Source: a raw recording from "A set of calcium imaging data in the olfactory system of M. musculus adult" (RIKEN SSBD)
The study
In vivo two-photon GCaMP imaging of the adult mouse olfactory system (sensory neurons, their axon terminals in glomeruli, and mitral/tufted cells), comparing activity under different nasal airflows and during odors at several dilutions.

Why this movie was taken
It is one of many recordings in a series pairing odor dilutions with continuous or periodic (artificial sniff) airflow. Here: mitral/tufted cells of the olfactory bulb (dendrites in glomeruli, inferred), amyl acetate 1:10000, continuous airflow (both inferred from labels); the odor itself may be pulsed. GCaMP variant not recorded. Both panels show the same 509 x 24 µm strip, 0.66 µm per pixel, enlarged 3x. Top, gray: fluorescence, fixed contrast, lightly smoothed. Bottom: dF/F against the mean of 41-46 s, 4 µm blur, detector offset not subtracted: black no change, red +30%, yellow +80%, white +150% or more, blue -25%, cyan -50%. 188 frames, 0.106 s apart, each the mean of 3 scans, cover 41.0 to 60.8 s of a 315 s recording. Stimulus times are not recorded; onset of the first of six presentations, about 48 s, is inferred from other sampled trials in the series. No motion or bleaching correction; no airflow trace.

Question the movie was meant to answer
Does mitral/tufted fluorescence change around the odor presentation under continuous airflow, and if so where, when and with what time course?

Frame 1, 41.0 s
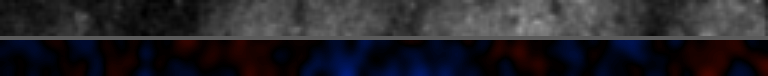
The mitral and tufted cells, the output neurons of the olfactory bulb, are near their pre-odor baseline. Each of these cells typically sends one apical dendrite into a single glomerulus, where its tuft receives glutamate from the axons of sensory neurons sharing one odorant receptor. Depolarization opens voltage-gated calcium channels and NMDA receptors, and GCaMP reports the calcium that enters. Periglomerular, short-axon and granule cells shape this output by inhibition, so an odor can excite some glomeruli and suppress others.

The strip crosses several broad GCaMP-rich patches separated by dimmer gaps, probably dendritic tufts of neighbouring glomeruli with juxtaglomerular tissue between them. Brightness here reflects expression and labelled dendrite density as well as resting calcium, so the brighter patches need not be more active.

Relative to the baseline mean, fluorescence deviates only weakly, up in some places and down in others. A slightly low stretch across the middle patches could be a lull in spontaneous activity, but noise or small tissue movement could produce it too. Dilute amyl acetate should test which glomeruli respond; steady airflow probably weakens the sniff-locked drive that normally paces them, leaving response timing to odor arrival, adaptation and local inhibition.

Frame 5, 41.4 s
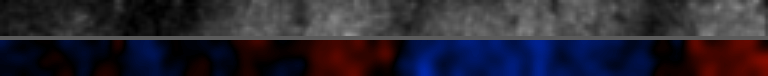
Individual glomerular tufts are now fluctuating separately, well before the expected odor. The patch at the far end of the strip was at or slightly below baseline, then rose by about 10% within about 0.1 s and stayed up for the next sample. A middle patch followed about 0.1 s later, by about 7%, while the broad patch between them stayed low and dipped to about -10% in places. Each change fills a patch and stops near its dim borders, which supports reading the patches as separate glomeruli and makes random noise less likely; a shift in focus remains possible.

The rises are probably spontaneous bursts. In other bulb recordings, external tufted cells burst intrinsically, and gap junctions and dendritic glutamate synchronize cells sharing a glomerulus. Airflow acting on mechanosensitive sensory neurons could also contribute. The low patch may be between bursts or locally inhibited. The earlier lull was not a stable state shared by all the middle patches, since one has now reversed.

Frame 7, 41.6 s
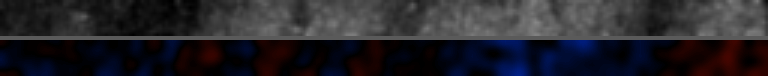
The burst-like activity is subsiding and the glomerular tufts are drifting back toward their resting range, still well before the expected odor. The raised middle patch faded over about 0.2 s to scattered weak remnants, while the far-end patch declined more partially and remains slightly above baseline. If these were brief bursts, calcium entry has slowed and extrusion and buffering are clearing it; a decay this quick would suit a short burst and a fast GCaMP variant, though the variant is unknown.

The broad low patch is also recovering, but unevenly: the part next to the middle patch reached baseline within about 0.1 s, while the rest stays mildly low. It may therefore contain more than one glomerulus, or tufts of cells that are not fully synchronized. Its partial recovery shows the dip was transient, which fits a gap between bursts or brief inhibition, but small tissue movement could also contribute.

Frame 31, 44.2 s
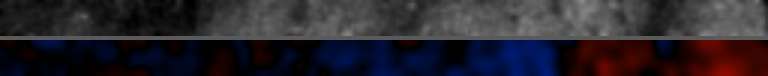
The glomerular tufts keep fluctuating before the expected odor, and the broad patch that was low now behaves as at least two units, probably separate glomeruli. Its inner part rose by roughly 10% at about 42.1 s while the part across a thin dim border stayed near baseline. The inner part later fell below baseline, and by 44.2 s the pattern has reversed: the outer part and the far-end patch are raised together, by about 6% and 10%, and the inner part is low by up to about 9%. At about 42.9 s a narrow zone beside that border rose slightly and largely alone, so cells within the inner part may not always be recruited evenly.

Such sharp, sign-changing borders favour spontaneous bursts within each glomerulus over a uniform brightness change. Because the baseline average includes these bursts, a low patch may simply be between bursts; lateral inhibition by short-axon cells is possible but not shown. Joint activity of the two outer patches could reflect shared input or coincidence. Any odor response must exceed this background of roughly 10%.

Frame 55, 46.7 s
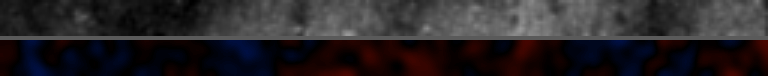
The glomerular tufts remain in spontaneous, pre-odor activity, with no sustained rise or fall. The paired elevation of the outer and far-end patches broke up at once: at 44.4 s the outer patch burst alone to about +12% while the far-end patch had already fallen below baseline, and by 44.6 s the outer patch was low too. By 46.3 s the outer patch was mildly raised and the far-end patch low, so their earlier joint activity was probably coincidence or brief shared input rather than fixed coupling.

The inner and outer parts, opposed at 44.2 s, rose together weakly at about 45.4 s along with the patch nearest the dim end of the strip, which had been low shortly before. The inner part then produced the largest burst so far, reaching roughly +10-17% across its width at 45.6-45.7 s and returning to baseline within about 0.2 s. It burst again at 46.6 s, to about +10% in places, while the outer part was slightly low, and by 46.7 s only a weak rise remained. Such shifting partnerships suit separate glomeruli that burst on their own and are only loosely linked, perhaps by short-axon cells or common airflow input. They argue against steady inhibition of one by the other.

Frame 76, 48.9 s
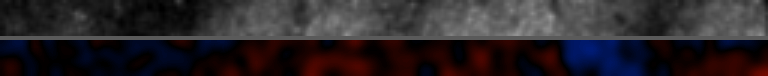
Around the inferred odor onset near 48 s, the tufts show no clear excitatory odor response, and spontaneous activity still dominates. The outer patch rose by roughly 10% at 47.1 s, stopping at its thin border with the inner part. At 47.5 s the rise was concentrated in a narrower zone, perhaps because only some tufts were still active or had burst again, and by 47.8 s the patch was below baseline. The middle tufts burst briefly at 47.6 s, also by only about 9%.

The outer and far-end patches were low together at 47.8-48.2 s, then parted: the outer recovered to about baseline at 48.6 s while the far-end dipped further, and by 48.9 s the outer was low and the far-end mildly raised. Such reversals suit gaps between bursts better than sustained odor-evoked inhibition, although a brief inhibitory effect on the outer patch cannot be excluded. The middle and inner tufts are weakly raised at 48.9 s, still within their earlier range. Odor may not yet have reached the receptors, or the dilute stimulus may recruit these glomeruli weakly.

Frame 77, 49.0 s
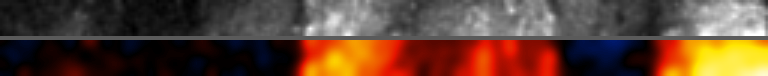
Odor-evoked excitation has probably begun: several glomeruli switch on together within one 0.1 s sample, about 1 s after the inferred onset. The far-end tufts jump from near baseline to roughly +80-100%, the middle patch to about +50-70%, and the inner part to a more uneven +20-45%. These rises are several times the earlier bursts and share a start those bursts lacked, so odor-driven sensory input is likelier than chance bursting. Glutamate from receptor axons, probably amplified by external tufted cells, would depolarize the tufts and open their calcium channels.

Selectivity is sharp. The outer patch, lying between two activated patches, stays mildly low, and the patch toward the dim end stays near baseline, which argues against a general brightness change or simple movement. The outer patch was already low at 48.9 s and has not dipped further, so lateral inhibition is not shown. Graded amplitudes probably reflect different receptor affinities for amyl acetate, though baseline fluorescence also affects dF/F.

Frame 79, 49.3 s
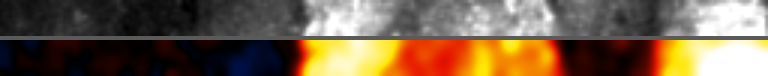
The odor-driven glomeruli are still accumulating calcium, but most are already slowing. Middle tufts climb to roughly +80-120%, nearly all of it by 49.2 s, and the far-end core passes +150%, where the display saturates and can hide further growth. Slowing could reflect adapting receptor input, growing periglomerular inhibition or calcium entry coming into balance with clearance; GCaMP kinetics also smooth the time course.

The inner part, weaker at first, is still rising, to about +45-80%. The zone between its core and the middle tufts rises in step with it but only to about +35-45%. Before the odor this zone fluctuated with the inner part and not with the middle tufts, so it probably belongs to the same glomerulus, with fewer or more weakly driven tufts in this plane.

The outer patch turns from mildly low to about +10% at 49.2 s and then only about +4%, which weakens the case for sustained lateral inhibition there, though scattered light from its bright neighbours could mask a small dip. The tufts toward the dim end are only slightly low beside the middle patch, within their spontaneous range, so excitation remains selective.

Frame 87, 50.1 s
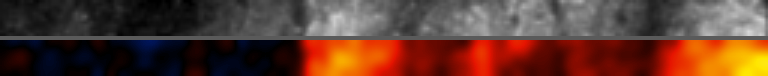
The odor response has turned from one rise into a rhythm. The middle and far-end tufts fall together by 49.6 s (to about +65% and +85% on average), rebound almost to their first peaks at 49.8-49.9 s, then fall further by 50.1 s. The peaks are about 0.5-0.6 s apart, so steady adaptation alone cannot explain this. Input probably arrives in waves, or local inhibition periodically interrupts bursting. In the companion recording of this strip, with one artificial sniff per 0.6 s, the same tufts also peak twice about 0.6 s apart; here residual breathing-linked drive is possible despite the labelled continuous airflow, but no airflow trace can test it. The quick falls mean calcium clearance outpaces entry between waves.

The inner part lags and adapts more: it keeps falling until 49.7 s, to about +20%, and recovers only to about +35% at 49.9 s, well short of its first peak, perhaps through weaker input or stronger inhibition.

The outer patch moves oppositely: raised by about 10% while its neighbours are in their trough at 49.5-49.7 s, at or just below baseline at their second peak, and raised again by about 13% at 50.1 s. The tufts on the dim side of the middle patch dip most, to about -5%, at 49.8 s too. Scattered light would follow the neighbours, and no sideways tissue shift accompanies the swings. Lateral inhibition therefore regains some support, although suppressed or differently timed receptor input could also produce this.

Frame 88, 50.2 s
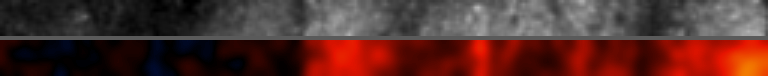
The driven glomeruli are losing calcium quickly, now falling well below the trough at 49.6 s. In about 0.1 s the middle tufts drop from an average of about +46% to +25%, and the far-end tufts from about +60% to +35%. Their excitation has probably weakened or paused, leaving clearance to dominate. The deeper trough could reflect receptor adaptation, accumulated periglomerular inhibition or waning odor, which the timing alone cannot separate. If the 0.5-0.6 s rhythm persists, another rise should come near 50.3-50.5 s.

The rest of the inner part also dims, but a narrow band within it loses less and stays near +26%. Some of its tufts may still be driven, or may clear calcium more slowly.

The outer patch is now at its highest since the odor rise began, about +15%, having climbed from just below baseline at 49.9 s as its neighbours fell. That timing fits release from lateral inhibition, but it is close to the size of an ordinary burst, and late excitation of its own would look the same. The tufts toward the dim end remain near baseline, so the decline is confined mostly to the excited glomeruli.

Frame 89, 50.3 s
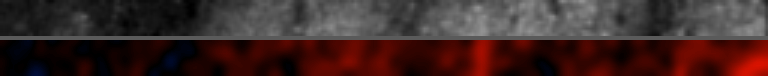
No rebound has begun. The driven glomeruli are still losing calcium, so excitation is probably paused or ending while clearance continues. In about 0.1 s the middle tufts roughly halve, from about +25% to +11%, close to their spontaneous range, and most far-end tufts fall to about +15%, with one corner near +25-30%. The spacing of 0.5-0.6 s rested on only two peaks, and the next wave would be due only now or in the next sample or two, so it may be slowing, stopping or not yet here. Waning odor, receptor adaptation and periglomerular inhibition remain possible causes.

The narrow band in the inner part also declines, to just under +20%, but now stands above its surroundings and the middle tufts. Its slower loss fits residual drive or slower clearance in those tufts.

The outer patch loses more than half of its elevation, so its gain at 50.2 s was brief and does not by itself establish release from inhibition. The tufts on the dim side of the middle patch become faintly positive, which could be release or an ordinary spontaneous fluctuation.

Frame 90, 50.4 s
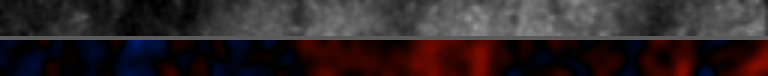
The far-end glomerulus has nearly finished unloading its odor-evoked calcium, and the middle tufts are close behind. In about 0.1 s most far-end tufts drop to within roughly 5% of baseline; only a small spot and the corner stay near +15%, and even the corner has lost close to half its signal. The middle tufts halve again, from about +11% to +5%. Neither glomerulus shows the third wave that would be due about now, so drive has probably ended and clearance is returning calcium to its resting level.

The narrow band in the inner part keeps falling, to about +13%, but still stands highest in the strip. The zone between it and the middle tufts stays near +10% instead of falling. Its tufts may be starting a late, weak wave, but one sample this small is within spontaneous fluctuation.

The outer patch settles around baseline. The tufts on the dim side of the middle patch slip back to about baseline, so their faint rise at 50.3 s was either a fluctuation or a very short release from inhibition.

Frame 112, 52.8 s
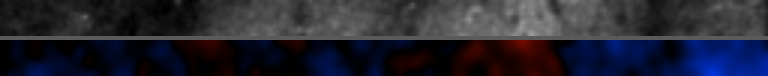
The odor response has ended in the strongly driven glomeruli, and the tufts have returned to separate, burst-like activity, with the far-end glomerulus now below its pre-odor level. Its tufts are low by about 5-10% in most samples from 51.1 s and drop further by 52.8 s, to about -13% on average. The middle tufts are also slightly low in most samples after about 51.4 s, by up to about 6%. This undershoot where excitation was strongest suits post-odor suppression, probably by periglomerular inhibition, afterhyperpolarization or adapted receptor input. The other glomeruli keep fluctuating around their old level, so a focus change would have to be local, and losing the bursts counted in the baseline would lower it by only a percent or so.

The inner part activates weakly once more at 50.5-50.7 s, with its narrow band back to about +20% and the rest near +10%, while the two strong responders stay at or near baseline. The delay from the last large peak makes a late, weak odor wave possible, but an ordinary burst is as large. The outer patch then brightens alone by about 15% at 50.8 s, stopping at its thin border with the inner part, and is near baseline by 51.2 s. Rebound from inhibition is possible, but a spontaneous burst explains it as well.

The inner part is mildly raised at 51.2-51.3 s and 51.6-51.7 s, low at 52.0-52.2 s and partly raised again at 52.8 s, all within its spontaneous range.

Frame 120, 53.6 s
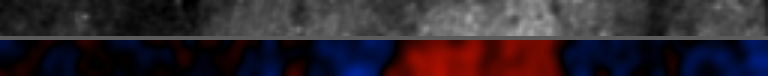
The inner part has probably fired a synchronized spontaneous burst. Its tufts fall from mildly raised to slightly low by 52.9 s, hover near baseline, then jump together to roughly +15% within one sample at 53.6 s. The rise fills the patch and stops sharply at its thin border with the outer patch, which stays slightly low, so it probably reflects one glomerular network. Gap junctions and dendritic glutamate could synchronize it, joining zones that earlier seemed subdivided. Its size matches pre-odor bursts, and the strongest odor responders do not join, so a renewed odor wave is unlikely.

The far-end glomerulus recovers from about -14% to around baseline by 53.2-53.3 s, dips to about -9% at 53.5 s and partly recovers. Its low state is therefore not continuous; pauses between small bursts or fluctuating inhibition would fit, and slight focus change remains possible. The middle tufts stay mildly low, by about 5-7%, from 53.0 s onward, so lingering inhibition, afterhyperpolarization or adapted input remains plausible in them.

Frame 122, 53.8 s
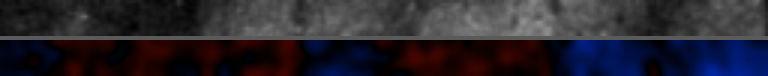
The burst in the inner part is ending: calcium entry has largely stopped, and clearance removes most of the signal within about 0.2 s. Its tufts fall from roughly +15% to about +8-10% at 53.7 s and then to a patchy few percent. A near-baseline gap briefly separates two halves at 53.7 s, so the burst may have ended unevenly within the glomerulus, though noise could do this at such low amplitude. The rapid, single rise and fall supports a short spontaneous burst rather than a new odor wave.

The outer patch turns lower as the inner part fades, and the far-end tufts follow by 53.8 s, to roughly -8% and -10%. Because the dip outlasts the burst, inhibition driven by the inner part is possible but not established; pauses between bursts also fit.

The tufts on the dim side of the middle patch become weakly positive up to the thin gap, while the middle tufts remain mildly low but less so than at 53.6 s. Their apparent suppression is therefore easing or fluctuating, and slight focus change could contribute.

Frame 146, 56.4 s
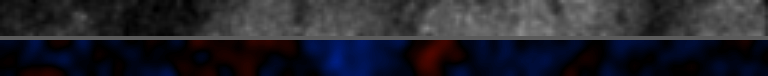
The glomeruli continue bursting separately, while the two strongest odor responders stay mostly quiet. Tufts on the dim side of the middle patch rise to about +11% at 54.7 s, stopping at the gap, while the inner part is low by about 9%. By 55.1 s they are near baseline and the inner part reaches about +11%, losing that signal within 0.2-0.3 s; the dim-side tufts then burst again, to about +9%, at 55.6 s. These brief, alternating bursts probably arise within local glomerular networks; one such sequence does not show mutual inhibition. Because the dim-side tufts can burst measurably, their silence during odor was probably true selectivity.

At 56.4 s only a corner of the inner part beside the middle patch brightens, by less than 10%, so its tufts are not always recruited together.

The middle tufts range from near baseline to about -9%, so the easing suggested at 53.8 s did not last. Far-end tufts also stay mostly low, reach about -15% at 55.9 s and return near baseline by 56.4 s. Fewer bursts after the odor, through lingering inhibition or adapted input, would explain both; the neighbouring glomeruli do not share the decline, which makes a general focus drift less likely.

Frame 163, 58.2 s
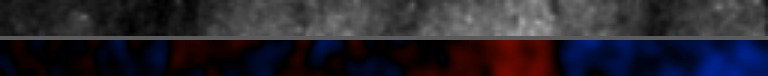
The inner part is bursting repeatedly, with its tufts recruited in different combinations. Weak activity stays in the corner beside the middle patch at 56.7 s, then favours the half next to the outer patch at 57.0 s; both halves reach roughly +10% at 57.3 s, split by a weaker band. After falling slightly below baseline at 57.8 s, mainly the outer-patch half rises at 58.2 s, to about +11%. The halves usually rise and fall together, and did so before the odor, so one glomerulus with uneven recruitment is the simplest reading; two tightly coupled neighbours cannot be excluded. Excitation could spread through shared dendritic glutamate, and bursts this weak leave room for noise in their apparent shape.

The outer patch is low, by about 6%, at 57.0, 57.3 and 58.2 s, when its neighbour is high, which modestly supports lateral inhibition; yet both are raised at 57.5 s, so the opposition is not fixed.

The far-end tufts swing between near baseline and about -11%, and the middle tufts reach baseline at 57.4-57.6 s before dipping again. Intermittent pauses therefore fit better than steady post-odor suppression.

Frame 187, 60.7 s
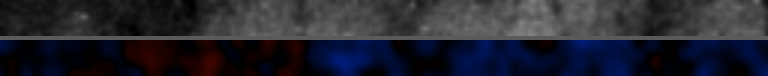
The glomeruli are still bursting separately, with no second odor-like response, and the strongly driven middle tufts remain mostly below their pre-odor level. They average about -4% from 58.6 s to 60.7 s and dip to about -8%, but touch baseline briefly at 58.8-58.9 s and 59.2 s, while the tufts across the gap burst to about +9% at 58.9-59.0 s and +10% at 60.2-60.3 s. Adapted input, lingering inhibition or a loss of bursts could explain this low level with brief interruptions. The far-end tufts vary in the same way, from about -9% at 59.0 s to about baseline at 59.4-59.6 s.

The inner and outer parts often alternate: the outer is weakly raised when the inner is low at 58.6 s, and when the inner's adjacent half is low at 59.8 s, but slightly low when the inner rises at 59.4 s. Both are near baseline at 59.0 s and low at 60.7 s, so any lateral inhibition between them is probably weak or intermittent.

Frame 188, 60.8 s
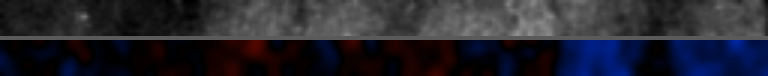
The middle tufts have left their low state again: within about 0.1 s they recover from about -6% to baseline, with weak positive spots beside a still-low edge. The zone toward the inner part and much of the inner part recover too, while the tufts across the gap stay weakly raised, so several glomeruli may share brief excitatory input or release from inhibition.

The outer patch remains low, at about -9%, with a sharp edge at its thin border with the inner part, and the far-end tufts dip further to about -8%. The borders between glomeruli hold their place, so sideways tissue movement is unlikely to produce these opposite changes; a small change in depth cannot be excluded. All are within the range of ordinary fluctuation.

This is no second odor response: the swings are small and the strongest responder does not join. Across the segment, only the rise from 49.0 s stands clearly above spontaneous activity, selective and over within about 1.5 s.

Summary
Mitral and tufted cells carry odor information out of the olfactory bulb. Their apical tufts receive receptor-axon glutamate within glomeruli, while local interneurons shape their firing; GCaMP reports the resulting calcium entry. The strip holds five units that fluctuate as wholes and independently of each other: dim-side, middle, inner, outer and far-end, probably one glomerulus each. From 41 to 48.9 s they fluctuated separately by roughly 5-17%, probably through spontaneous bursts synchronized within each glomerulus. At 49.0 s the far-end, middle and inner tufts rose together. By 49.3 s the middle tufts averaged about +110% and the far-end core exceeded +150%, while the outer patch between activated glomeruli and the dim-side tufts stayed within about 10% of baseline. The driven tufts dipped at 49.6-49.7 s, rebounded at 49.8-49.9 s, then lost most of their signal by 50.4 s as clearance outpaced entry. The outer patch moved in the opposite phase, highest (about +10-15%) when its neighbours were falling or low. Afterwards, separate bursting of about 10-15% resumed in the inner, outer and dim-side tufts, while the two strongest responders stayed mostly below baseline, on average about 4% (middle) and 6% (far-end).

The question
The movie answers this partly. Fluorescence clearly rises near the inferred odor time, starting at 49.0 s, peaking at 49.3 s and again at 49.8-49.9 s, and ending by about 50.4 s, apart from a weak tail in a narrow band of the inner part to about 50.7 s. It is strongest in the far-end and middle glomeruli and weaker in the inner part. The frame at 48.9 s shows the pre-response state; 50.2 s shows the selective response already declining; 53.8 s shows it gone. Amplitude and spatial selectivity favour odor drive over spontaneous bursting or movement, and the companion recording with periodic airflow excites the same three glomeruli, starting about 0.3 s earlier. There, ongoing activity follows the 0.6 s artificial sniffs, most strongly in the outer patch; here no such rhythm is evident before the odor. However, stimulus times are inferred, this segment holds one presentation, and no airflow trace or blank trial is available, so latency, reliability and cause remain unproven. Percentages understate the true change because the detector offset is included.

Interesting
1. The two strongest responders stayed mostly low for 10 s after the odor, while the other glomeruli kept their old level. The companion recording shows the same two staying lowest. Lingering inhibition, afterhyperpolarization or receptor adaptation could reduce their tonic activity or bursts. Confidence is moderate: a general focus drift or bleaching would lower all glomeruli, and lost bursts in the baseline account for only a percent or so. Averages over all six presentations and blanks, with receptor-axon imaging, would test this.

2. The response had two peaks about 0.5-0.6 s apart despite the continuous airflow label, suggesting residual breathing-linked input or periodic local inhibition. The dip and rebound are clear, but a rhythm is uncertain from two peaks. Recording respiration and intranasal pressure, and imaging receptor axons, would separate these.

3. The outer patch, and more weakly the dim-side tufts, moved opposite to the driven glomeruli during the odor. In the companion recording both fall below baseline while the driven glomeruli are active, and then rebound. Lateral inhibition could do this, but strong lateral inhibition was scarce in other recordings (PMC6367436), and suppression of mitral/tufted calcium has mostly accompanied reduced glutamate input (PMC8059884). The opposition is fairly secure during the odor; between inner and outer it is weak afterwards and absent before. Imaging glutamate on the same tufts and silencing short-axon cells would test it.

